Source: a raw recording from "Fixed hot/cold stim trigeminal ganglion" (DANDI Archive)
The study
Two-photon calcium imaging in larval zebrafish while flowing water is warmed and cooled in a fixed sequence, asking how trigeminal ganglion neurons (head somatosensory neurons) respond to hot and cold. The study description also names the lateral hypothalamus.

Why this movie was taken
It is one of several planes from fish 83 (6 days post fertilisation, nac -/-), each with its own run; not selected for its content. Elavl3-H2B:GCaMP6s labels neuronal nuclei, brighter as calcium rises. The file name says 'vglut', possibly an unlisted second label. One single-panel plane (index 2) is aimed at the trigeminal ganglion; neighbouring brain and ganglia may be included, and no structures are labelled. Clip 0-1073 s, 198 frames, 13 raw frames (5.4 s) averaged each; 0.434 µm pixels, field about 167 µm. Temperature: about 24.6 °C at start, 18.3 at 76 s, 25 at 102 s, 30.7 at 160 s, 34 at 223 s, 32 until 319 s, cooling to 17.8 by 411 s, held to 496 s, 25 at 539-625 s, 32.5 at 659-730 s, 25.4 at 806 s, 18 at 920-970 s, 29 at 1020 s, 25.2 at 1050 s, 32.9 at end. Fixed contrast, smoothed; no motion or bleaching correction by the preparers. Sideways or depth shifts can mimic activity; brief events are blurred. Orientation may be rotated or mirrored.

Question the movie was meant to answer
Does nuclear fluorescence change with water temperature, in which cells, and when relative to warming or cooling?

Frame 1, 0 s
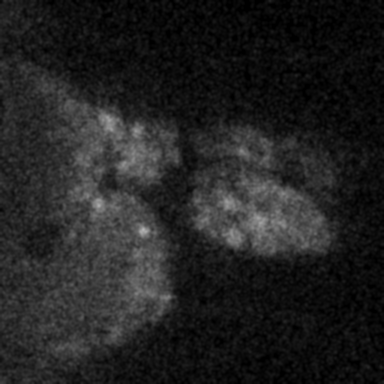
Trigeminal sensory neurons tell a larval zebrafish how warm the water on its head is. Their cell bodies cluster in a ganglion beside the hindbrain; each sends one branch into the skin of the head and another into the hindbrain, where it releases glutamate. In other work, larval trigeminal neurons include heat-activated cells, some dependent on channels such as TRPV1, and cells that respond to cooling. Firing lets calcium in through voltage-gated channels, and the rise spreads to the nucleus, where H2B-GCaMP6s reports it with a lag of seconds. The cycles of cooling and warming will test whether cells follow absolute temperature, its rate of change, or only one direction.

Here a broad, dim expanse is probably brain, while a compact oval group of nuclei across a dark gap is probably a ganglion, plausibly the trigeminal, with a fainter group alongside. A third cluster abuts the brain; its identity is uncertain.

At 24.6 °C, near rearing warmth, the system is at its starting baseline. The oval group has moderate signal with a few brighter nuclei, and isolated bright nuclei dot the brain side. One frame cannot distinguish ongoing firing from high indicator expression, so these cells are not yet thermally responsive by evidence.

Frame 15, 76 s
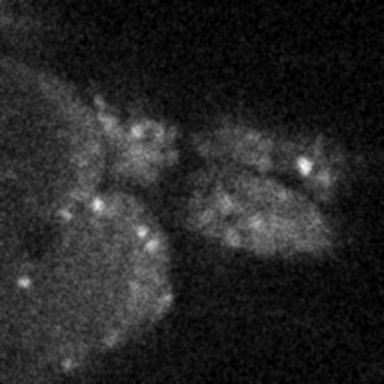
A few neurons switch on as the water cools to 18.3 °C, while most stay quiet: the first sign of sparse, cold-linked activity. In the faint group beside the oval ganglion, one nucleus is weakly visible by 65 s and becomes the brightest in the field by 76 s, with a weaker neighbour. Separate brain nuclei also brighten, including one deep cell already clear at 60-65 s, near 20 °C. These changes are local, and the oval ganglion keeps both its position and its nuclear pattern, so neither sideways drift nor a change of depth is a likely cause.

Cooling probably depolarises a sensory subset, with calcium entry following its firing. Zebrafish lack TRPM8, the main mammalian cold channel (PMC4614861), so the transducer is uncertain. Active brain cells could be relaying input from sensory neurons outside this plane.

The oval ganglion shows no recruitment and its overall signal barely changes. If cold-sensing trigeminal neurons are in this field, they may therefore sit in the faint group. One cooling cannot yet separate cold responses from spontaneous activity.

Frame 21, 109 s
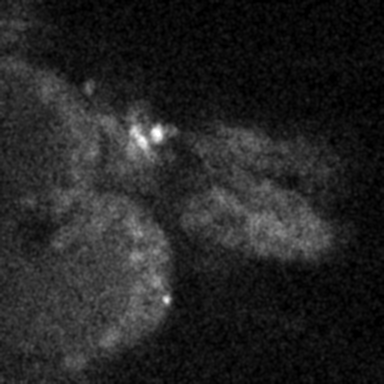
The cold-linked activity switches off as the water warms, and a different set of cells then lights up. The bright neuron beside the oval ganglion is still strong at 82 s, falls by 87 s and is nearly gone by 93 s, along with its weaker neighbour. The deep brain cell fades sooner, and the brain-edge nuclei more slowly. The oval ganglion's nuclear pattern barely shifts through 93 s, so this is probably calcium being cleared after firing stops. The water was still near 23 °C, below its starting warmth, which suggests these cells need either active cooling or stronger cold.

In the cluster abutting the brain, two nuclei brighten at 103 s, as the water passes 25 °C, and flare by 109 s. Warming may be driving them, making this cluster a candidate sensory group. They begin to brighten while the oval ganglion still holds its starting pattern, which favours real activity. By 109 s that pattern has started to change, so a depth shift could be adding to the flare. The oval ganglion shows no clear recruitment.

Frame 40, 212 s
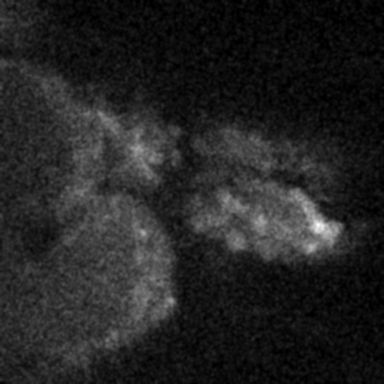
The oval ganglion stays quiet until about 202 s, then its outer end fires as the water climbs from 28.7 °C: nuclei there brighten at 207 s and flare by 212 s, near 33 °C, while the brain does not brighten. Heat-gated channels such as TRPV1 opening past a threshold could recruit many sensory neurons together like this, and it would strengthen the trigeminal identification. The ganglion has just regained much of its starting pattern, so nuclei newly entering the plane are an unlikely cause. In a neighbouring plane of the same fish, run separately, this end also burst at 206-212 s, and at the earlier rise to 30.8 °C.

The cluster abutting the brain behaves differently. Its bright pair holds through a dip to 23.9 °C, and both weaken by 153 s as the ganglion's pattern recovers; the inner one then rebrightens from 158 s, stays bright to 196 s and is lost by 202 s. Both bright spells coincide with a change of depth. However, in the neighbouring plane the inner site also lights on this rewarming and stays bright at 147 s with that plane back at its starting pattern, then fades above 30 °C. It is probably a neuron driven by mild warmth.

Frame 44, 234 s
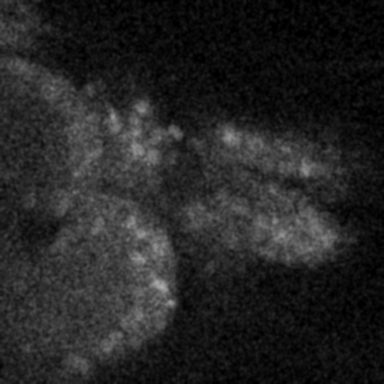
The oval ganglion's heat burst is brief. The flare at its outer end weakens by 218 s and is gone by 223 s, just as the water peaks near 34 °C, so these neurons are not showing sustained firing to heat. They could have adapted quickly, since nuclear calcium can clear in seconds once firing stops. Only afterwards, from about 229 s, does the ganglion's outline change, its inner half dim, and brain-edge and neighbouring-cluster nuclei sharpen together. Calcium alone would not reshape a ganglion, so the tissue has probably moved in depth, but too late to explain the burst.

In the faint group alongside, one outer nucleus emerges from 218 s and a second, inner one by 234 s. They could be heat-driven sensory neurons, but they sharpen during the shift. One brain-edge spot peaks at 218-223 s, then dims as a neighbour brightens, which is no clearer. The warm-linked neuron of the cluster abutting the brain stays dim, although the ganglion has a pattern much like that of 180 s, when it was intense. Heat may therefore silence it. Holding at 32 °C should help separate activity from movement.

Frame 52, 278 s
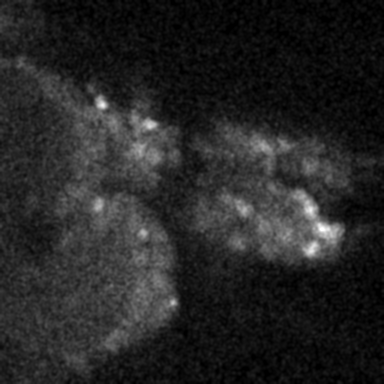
Neurons at the outer end of the oval ganglion fire in a sudden burst while the water sits near 32 °C, so a new temperature step is not the trigger. Several nuclei along that margin are dim at 272 s and intense by 278 s, and one in the inner half brightens too. A weaker flare there at 251 s is gone by 256 s, so activity at this end is intermittent, not a sustained heat signal.

One nucleus in the cluster abutting the brain and one at the brain edge have been climbing since about 250 s, after the water slipped from 34 to 32.4 °C; both step up at 278 s, when a separate brain cell joins. Shared timing could reflect a struggle, perhaps provoked by heat, that excites touch-sensitive neurons. The tissue also jumps sideways as the burst appears, by less than a micrometre, which fits a struggle but is too small to light several nuclei by itself.

The inner of the two faint-group nuclei fades by 272 s and the outer one weakens, so they do not track sustained heat.

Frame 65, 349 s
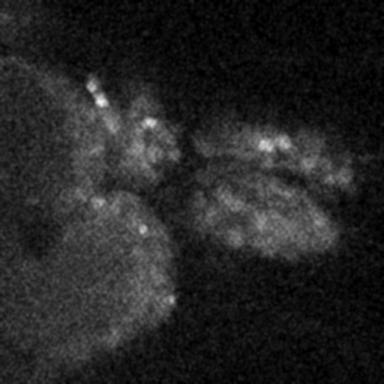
Cooling appears to recruit the faint group beside the oval ganglion again, while the oval group stays quiet. Two adjacent nuclei, weakly visible during the warm hold, brighten from about 338 s, after the water starts to cool at 319 s, and are strong at 349 s; a few nuclei further out also rise. The water is still near 28 °C, above the starting temperature, so if this is firing, these neurons sense falling temperature rather than absolute cold. They are not the cells that lit in the first cooling, whose sites lie further out and are still much dimmer.

A row of nuclei at the brain edge and one in the neighbouring cluster strengthen over the same period. They had already begun to rise during the warm hold, and the ganglion's pattern is still returning slowly toward its starting state, so a depth change may add to any cooling drive. The gradual rise in fixed nuclei makes activity plausible.

The oval ganglion's burst is over by 289 s, with only a faint return along its outer margin at 300 s. That confirms a brief event, not sustained heat signalling.

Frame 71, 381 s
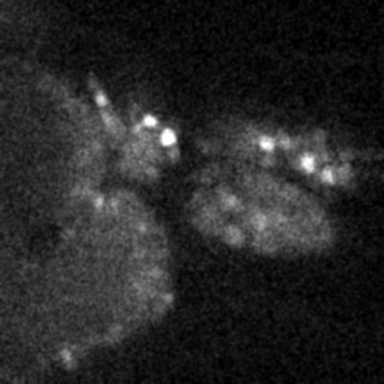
As cooling continues, neurons outside the oval ganglion are recruited in stages. In the faint group beside it, two nuclei further out brighten from about 370 s and are strong by 381 s, at the same sites that lit as the water neared 19 °C in the first cooling. The inner cell of the earlier pair stays bright, but its partner fades from 365 s. With the water passing from 24 to 22 °C, the late cells may need deeper cold than the pair, whereas the fading partner may signal early cooling and then adapt. Repetition at fixed sites strengthens the case that this group contains cold-sensitive, plausibly trigeminal, neurons.

In the cluster abutting the brain, the neuron facing the faint group climbs steadily from 365 s to become one of the brightest in the field, and the already active neuron at the cluster's outer edge strengthens. This cluster therefore contains cells active during cooling as well as those that flared on warming.

One brain-edge nucleus fades while its neighbour stays bright. The oval ganglion shows no comparable recruitment and has nearly regained its starting pattern, which argues against a general rise in brightness with cold or a large depth change.

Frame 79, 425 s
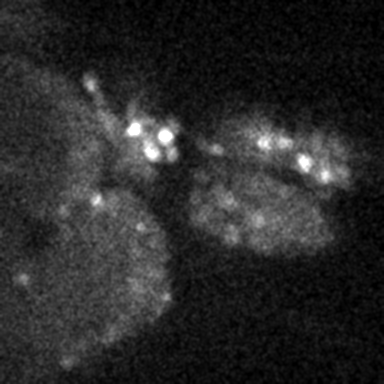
The cold response broadens as the water falls to 17.8 °C, then partly changes hands as the temperature levels off at 411 s. In the cluster abutting the brain, an outer-margin neuron emerges by 398-403 s and is intense by 409 s, while a deeper one climbs more slowly and is strong by 425 s. The neuron at the cluster's outer edge that was active from early in the cooling fades between 414 and 425 s, and a brain-edge nucleus fades with it, yet the neuron facing the faint group stays intense. Some cells may need stronger cold and others may signal mainly the drop, dividing a cold stimulus into depth and change.

In the faint group, the two outer neurons remain active but slightly weaker 14 s into the hold, which is too early to call sustained firing. The inner cell dims slightly as its partner partly recovers, weakening my 381 s suggestion that the partner simply adapted.

A deep brain cell and a brain-edge nucleus also appear from 398 s, near 19 °C; both sites were active in the first cooling, so they may receive cold input. The oval ganglion stays quiet with its nuclear pattern preserved, which makes depth drift an unlikely source of these handovers.

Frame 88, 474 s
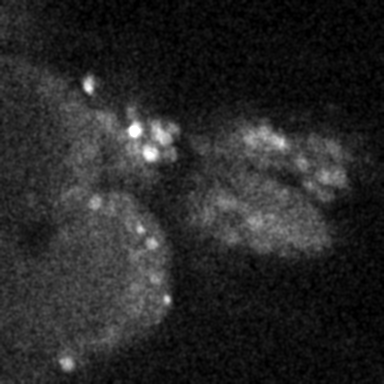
Steady cold now separates neurons that keep firing from those that relax. In the cluster abutting the brain, two neurons stay intense through 474 s, about a minute after the water reached 17.8 °C, while the bright one facing the faint group falls between 430 and 447 s and then holds well above its resting level. Calcium left from the drop should have cleared by now, so the persistent pair probably signals cold itself. The relaxing cell looks mixed, with a strong response to cooling or its first moments and a smaller sustained part, perhaps through partial adaptation. The brightest nuclei saturate the picture, so slight early declines would be hidden.

In the faint group, one outer neuron declines to near its neighbours' level by 474 s, but the other settles at a moderate, steady signal, so they seem to adapt to different degrees. The inner cell dims by 436 s, but its partner stays moderately active.

The deep brain cell is lost by 436 s although the cold continues, whereas several brain-edge nuclei strengthen unevenly from about 447 s. The oval ganglion remains unrecruited and keeps its pattern, so depth drift is unlikely to explain these changes.

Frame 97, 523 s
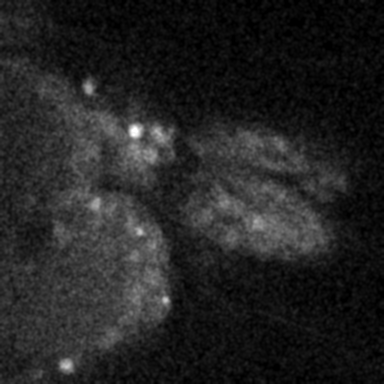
Warming releases much of the cold drive, but not equally in every neuron. In the cluster abutting the brain, the deeper of the two persistent neurons stays intense through 507 s, weakens by 512 s and is only slightly above its neighbours at 523 s, when the water has reached about 22 °C. Firing through the hold and falling on rewarming is what a neuron signalling cold itself should do. Its outer-margin companion stays bright throughout, so it may switch off at a higher temperature or be less tied to cold. The neuron facing the faint group, which kept a reduced signal through the cold, falls with the deeper cell, so that signal was probably cold-driven too.

In the faint group, the partner cell and an outer nucleus remain active to about 512-517 s, then drop together by 523 s, as a sustained cold response should. The deep brain cell also returns briefly at 490-501 s, late in the hold.

The oval ganglion stays unrecruited and keeps its main nuclear pattern, with only a slight sideways shift, which argues against general dimming or a change of depth.

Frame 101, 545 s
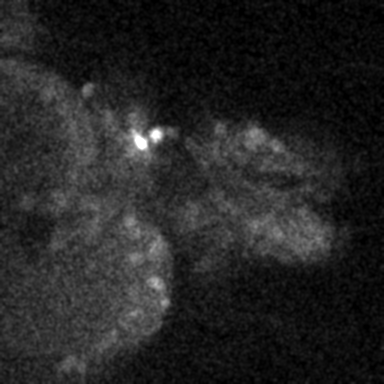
Within the cluster abutting the brain, activity passes from a cold-linked neuron to warming-linked ones as the water reaches 25 °C. The outer-margin neuron that outlasted its persistent companion stays bright through 534 s, then fades by 545 s, consistent with a higher switch-off temperature. The nucleus touching it appears at 534 s and is intense by 539 s, while a second, beside the now dim neuron facing the faint group, brightens on the same schedule. The same two sites flared near 25 °C during the first warming, so my 109 s idea of warming-driven cells regains support, alongside cold-linked ones.

The tissue is also clearly changing depth: the oval ganglion's inner half dissolves, two isolated cells near the brain dim and different brain-edge nuclei emerge. A similar change accompanied the 109 s flare, so nuclei entering the plane probably add to the brightening. Movement is not the whole story, because the pair stayed dim in heat at 234 s, when the plane had shifted in a similar way. In a neighbouring plane of the same fish, the touching nucleus is dim through the cold and lights abruptly at about the same moment of rewarming.

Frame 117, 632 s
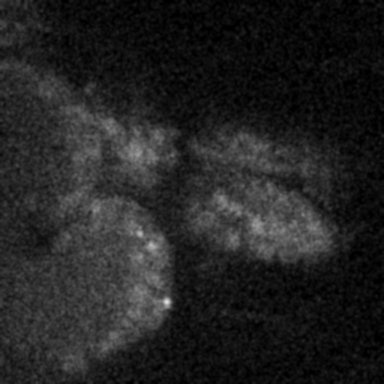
The pair of neurons in the cluster abutting the brain outlasts the warming step, staying bright for more than 30 s at a steady 25 °C. While their surroundings change little, to 572 s, they dim only slightly. They weaken by 588 s, a trace remains at 605 s, and they are lost by 615 s, as the oval ganglion's inner half re-forms, so they are probably leaving the plane. In a neighbouring plane of the same fish, the touching nucleus is at its brightest near 600 s, after that plane has largely regained its starting pattern. Sustained firing at mild warmth after cold is therefore the better account. A nucleus that is simply always bright is unlikely, since this one was dim there through both heat and cold.

In the faint group, one already visible nucleus flares at 556-561 s and is gone by 572 s. With no temperature step to trigger it, this looks like brief spontaneous or touch-related firing.

The oval ganglion's nuclei regain contrast gradually from 588 s, mostly before rewarming begins at 625 s, so this is more likely refocusing than heat recruitment. One brain-edge nucleus also brightens, with the same ambiguity.

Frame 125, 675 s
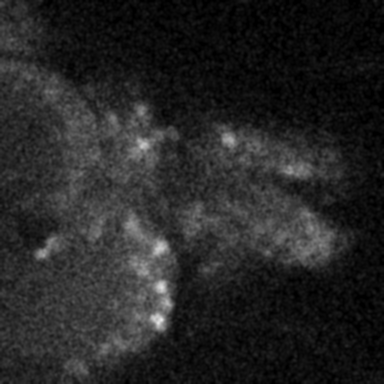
The oval ganglion's outer end flares again as rewarming peaks: several nuclei brighten together at 659 s, when the water reaches 32.5 °C, stay bright at 664 s and are gone by 670 s although the heat holds. The first warming produced the same brief flare near 33 °C, and the ganglion's outline and a fixed brain-edge spot are still largely preserved at 659 s. Two warmings have now each drawn a burst near 32-33 °C, which supports threshold-like recruitment with fast adaptation, though other bursts at this end came without a temperature step.

In the faint group, an outer and an inner nucleus brighten between 664 and 675 s, at or near sites that rose in the first heat, suggesting slower heat-linked cells. In the cluster abutting the brain, the touching, warming-linked nucleus rises modestly from 654 s and persists.

By 670-675 s, the oval ganglion loses its inner structure and tissue appears below it, so depth is changing again. At 675 s a deep pair and several brain-edge nuclei also flash together. That is too abrupt and too patchy for slow depth movement alone, and could be the brain responding to heat or driving a struggle.

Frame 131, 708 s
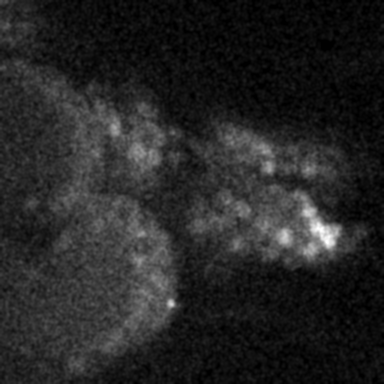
Neurons at the outer end of the oval ganglion fire in another sudden burst, about 50 s into steady heat. They are only moderately bright at 703 s, and by 708 s several are intense and one further inside has joined. Bursts here have come during both hot periods, either late in warming or well into the hold, and not in the cold. A burst on reaching about 32-33 °C, with irregular repeats while the heat lasts, fits best. Heat could excite these cells directly, or it could provoke struggles that drive touch-sensitive neurons.

The brain cells that flashed together at 675 s are much weaker by 681 s, while the ganglion's depth is unchanged, so that flash was probably real, brief firing. The tissue then drifts slowly back toward its earlier depth: other brain-edge nuclei disappear by 697 s and a small brain-edge spot returns. At 708 s it also jumps sideways by under a micrometre, which fits a struggle but is too small to light several nuclei.

The faint group's inner nucleus fades by about 703 s, and the neighbouring cluster's by 692 s, despite the heat, through adaptation, drift or both.

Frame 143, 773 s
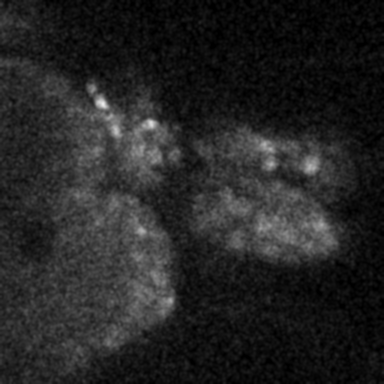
Neurons at the oval ganglion's outer end keep firing in bouts until the heat is removed. They dim by 714 s but flare again at 719 and 724 s, when a different nucleus is the brightest, and quieten by 735-741 s as cooling starts at 730 s, with only weak flickers afterwards. Firing that repeats in heat and subsides on cooling supports a heat-favoured drive, direct or through struggling.

Cooling then recruits neurons outside the oval ganglion while the water is still 29-32 °C, warmer than at the start. In the faint group, one outer nucleus, only moderate through 741 s, brightens from 746 s and is strong by 757-773 s, whereas its inner neighbour changes little. A row of nuclei at the brain edge and one at the outer edge of the cluster abutting the brain stir from about 724 s and climb steeply from 746 s. Similar sites climbed during the first cooling from 32 °C, so a response to falling temperature gains support over absolute cold. The brain-edge row could be sensory neurons or targets relaying their input.

The ganglion's pattern is still drifting back toward its starting state, so a depth shift that repeats with cooling remains a rival explanation, especially for the row.

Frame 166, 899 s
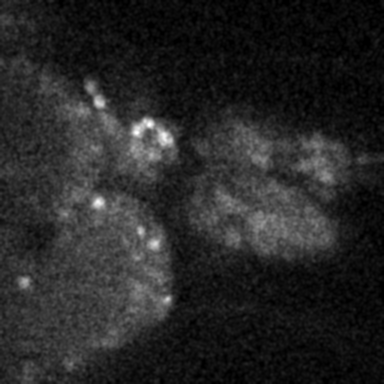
Cooling recruits neurons outside the oval ganglion in two waves, each tied to falling temperature. In the first, the neuron at the outer edge of the cluster abutting the brain and one brain-edge nucleus are intense by 795 s as the water passes 27 °C. They fade between 822 and 850 s, after cooling slows near 25 °C at 806 s. The same two sites fell silent when the first cooling stopped at 17.8 °C, so they probably signal the rate of fall rather than a temperature. In the faint group, the nuclei active at 773 s fade while another flares at 817 s and is gone by 855 s.

The second wave builds from 877 s as cooling resumes. The same edge neuron and brain-edge nucleus relight. By 899 s, near 20 °C, the neuron facing the faint group is strong and the outer-margin neuron, a separate cell that stayed weak in the first wave, is starting to rise. Deep brain and brain-edge cells have joined, and the faint group's outer part has risen. Similar sites were active in earlier cold, which favours neurons needing deeper cold.

The oval ganglion stays unrecruited and is close to its starting pattern by 899 s, so these newcomers are unlikely to be a depth artefact.

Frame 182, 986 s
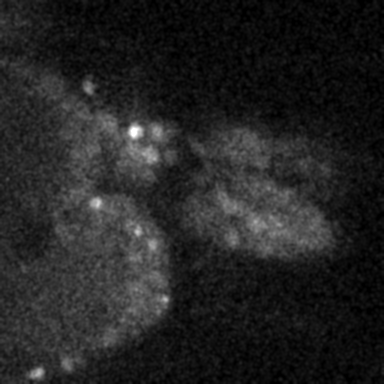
The second cold hold largely replays the first, which is the strongest evidence so far that the cluster abutting the brain contains cold-responsive neurons with different dynamics. The cluster's edge neuron and its brain-edge counterpart peak by about 915 s and fade by 948 s, once cooling ends at 920 s. The outer-margin and deeper neurons become intense by 926-937 s and persist to 970 s. The neuron facing the faint group stays intense to 953 s, then relaxes within the hold. By 986 s, with the water near 22 °C, the deeper cell has dropped sharply but its outer-margin companion remains bright, again suggesting a higher switch-off temperature.

In the faint group, two outer neurons brighten by 915-926 s; one fades by about 959 s and the other is lost by 986 s, as warming begins.

The deep brain cell comes and goes during steady cold, yet every bout so far has fallen below about 21 °C, so it could relay cold intermittently. The oval ganglion stays unrecruited with its starting pattern preserved, which argues against a general brightness or depth change.

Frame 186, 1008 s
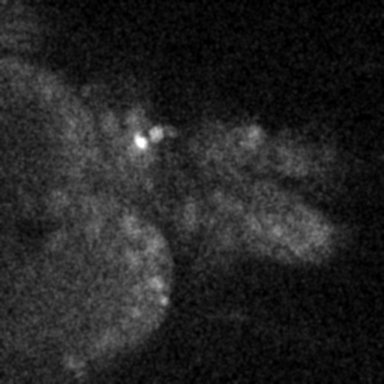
The cluster abutting the brain repeats its handover from a cold-linked neuron to warming-linked ones, as the water passes 25 °C at about 993 s. The outer-margin neuron is bright through 991 s, shares its signal with a touching neighbour at 997 s, and is lost by 1008 s, when the neighbour is the brightest cell in the field. A second warming-linked nucleus, beside the neuron facing the faint group, strengthens by 1002 s and stays bright, while the deeper cold-linked cell disappears. Both margin nuclei are visible at once at 997-1002 s, so this is not one cell sliding sideways. The 534-545 s sequence thus recurs, as opposing cold-off and warm-on responses would predict.

Depth movement recurs too, but slightly later. The neighbour is already brightening at 997 s while the oval ganglion still holds its starting pattern; by 1008 s the ganglion's inner half dissolves and a new brain-edge nucleus emerges. Activity therefore seems to lead, with the shift bringing the same cells into better view.

One faint-group nucleus brightens at 1008 s, too late to separate from that shift. The oval ganglion's outer end shows no burst.

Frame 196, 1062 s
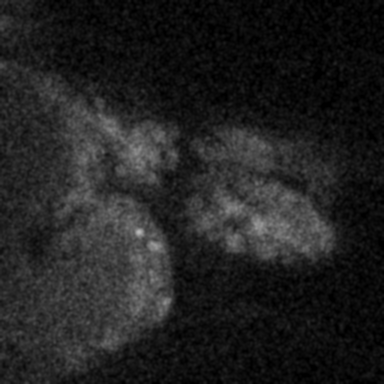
The short warm pulse, to 29 °C at 1020 s and back to 25.2 °C by 1050 s, is consistent with neurons active over a band of mild warmth. In the cluster abutting the brain, the brightest one stays intense through 1051 s, during both warming and cooling, while the second dims at 1024-1035 s and partly recovers by 1046 s. As warming resumes, both are lost by 1062 s and many dim nuclei fill the cluster. The oval ganglion regains its inner half in the same interval, so they have probably left the plane. In a neighbouring plane of the same fish, the brightest one is still intense near 1060 s, with that plane back at its starting pattern. A continually bright nucleus is unlikely, since this site was dim there through most of the cold and the heat holds.

The oval ganglion's brightening is mainly a depth change rather than heat recruitment. Its outer end does not burst, as expected if it needs more than 29 °C.

In the faint group, one nucleus flares near the warm peak at 1013-1019 s and fades by 1024 s; others brighten at 1040-1046 s during cooling, then weaken. Opposite thermal preferences are possible, but movement confounds both.

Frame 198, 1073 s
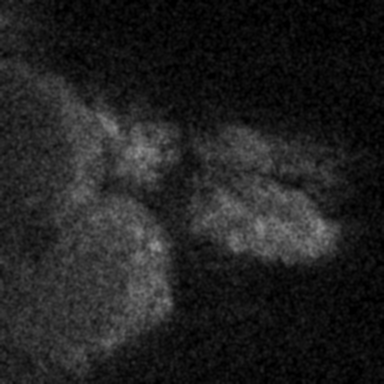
The oval ganglion's outer end brightens modestly as the water reaches 32.9 °C, for the third time late in a warming. Nuclei along that tip stay even with their neighbours through 1068 s and rise slightly at 1073 s. That fits a heat-favoured burst starting near 32-33 °C, but this rise is far weaker than the earlier ones and rests on one final frame. The tip also extends outward and the nuclear pattern loses contrast, so movement could account for it.

The brain does not join in: its small edge spot fades while a neighbouring one persists. The cluster abutting the brain stays evenly dim, with none of its earlier bright neurons returning in heat. That fits cells confined to cold or to mild warmth, although the warm-linked pair may simply be out of the plane. The faint group also stays quiet.

Across the run, the repeated cold sequence in that cluster is the best evidence for thermal responses, with separate cells following the level and the fall of temperature. Warm-on responses there are now likely. The oval ganglion's bursts belong to the heat, but whether heat or struggling drives them is open.

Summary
Trigeminal neurons turn temperature at the head skin into firing that reaches the hindbrain. Calcium entering during firing also reaches the nucleus, where H2B-GCaMP6s reports it seconds late.

Here a few neurons brightened during the first cooling (76 s) and faded on rewarming (by 93 s). In the cluster abutting the brain, neurons joined in stages as the water neared 18 °C (381-425 s). Two persisted through the hold while a third relaxed partway; on rewarming the deeper one weakened before its outer-margin companion, still bright at 523 s. A similar sequence returned at 899-986 s. Another neuron at the cluster's edge, with a brain-edge partner, was active while the water was falling and faded when cooling stopped or slowed.

As the water rewarmed past 25 °C (103, 534 and 997 s), a different pair in the cluster lit up. The oval ganglion, plausibly trigeminal, stayed quiet in cold. Its outer end burst repeatedly at about 32 °C or above (212, 278, 659, 708 and 724 s). The tissue shifted in depth soon after each warming, which exaggerated some changes, but its pattern was stable through the cold.

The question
Yes for several cells. Level of cold: two cluster neurons stay bright through both cold holds and switch off in order on rewarming, with the oval ganglion's pattern unchanged. Falling temperature: the cluster's edge neuron and its brain-edge partner fade at 414-425, 822-850 and 926-948 s, each time cooling stops or slows, at very different temperatures. Their onsets are less clear, since they begin to rise in warm holds. Faint-group cells also respond, at repeated sites but less consistently.

Mild warmth after cold: the cluster's touching nucleus begins to brighten before each depth shift. In a neighbouring plane of the same fish it is bright at 147, 600 and 1060 s with that plane near its starting pattern, and much dimmer in most of the cold and in the heat holds. A warm-on response is therefore likely.

Heat: the oval bursts fall only in heat and recur in the neighbouring plane, but not at one fixed delay. Whether the cluster is trigeminal is unknown, and two cycles cannot settle any cell's tuning.

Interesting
1. Neurons within one small cluster divide the cold stimulus: some follow its level, one follows its fall, one mixes both. Fairly sure of the dynamics, unsure of the identity. Cold steps of varied depth and speed, plus tracing of their axons to identify the ganglion, would test this.

2. Several neurons at the oval ganglion's outer end burst together at 31 °C or above, on heat onset and then irregularly, some with small tissue jerks. They may be heat nociceptors, or touch neurons excited by heat-provoked struggles. In another larva, grouped ganglion bursts came at heat onsets but also at the first cold trough, which favours struggling or arousal there. Sure of the bursts, unsure of the cause. Tail tracking, paralysis, TRPV1 loss and local touch could separate these.

3. The outer-margin cold neuron hands over to a touching warm-linked neighbour near 25 °C twice (534-545 and 991-1008 s). Opposing cold and warm tuning in adjacent cells is likely, with depth movement sharpening the exchange. Moderately sure. A calcium-insensitive nuclear label would show whether both stay in focus.

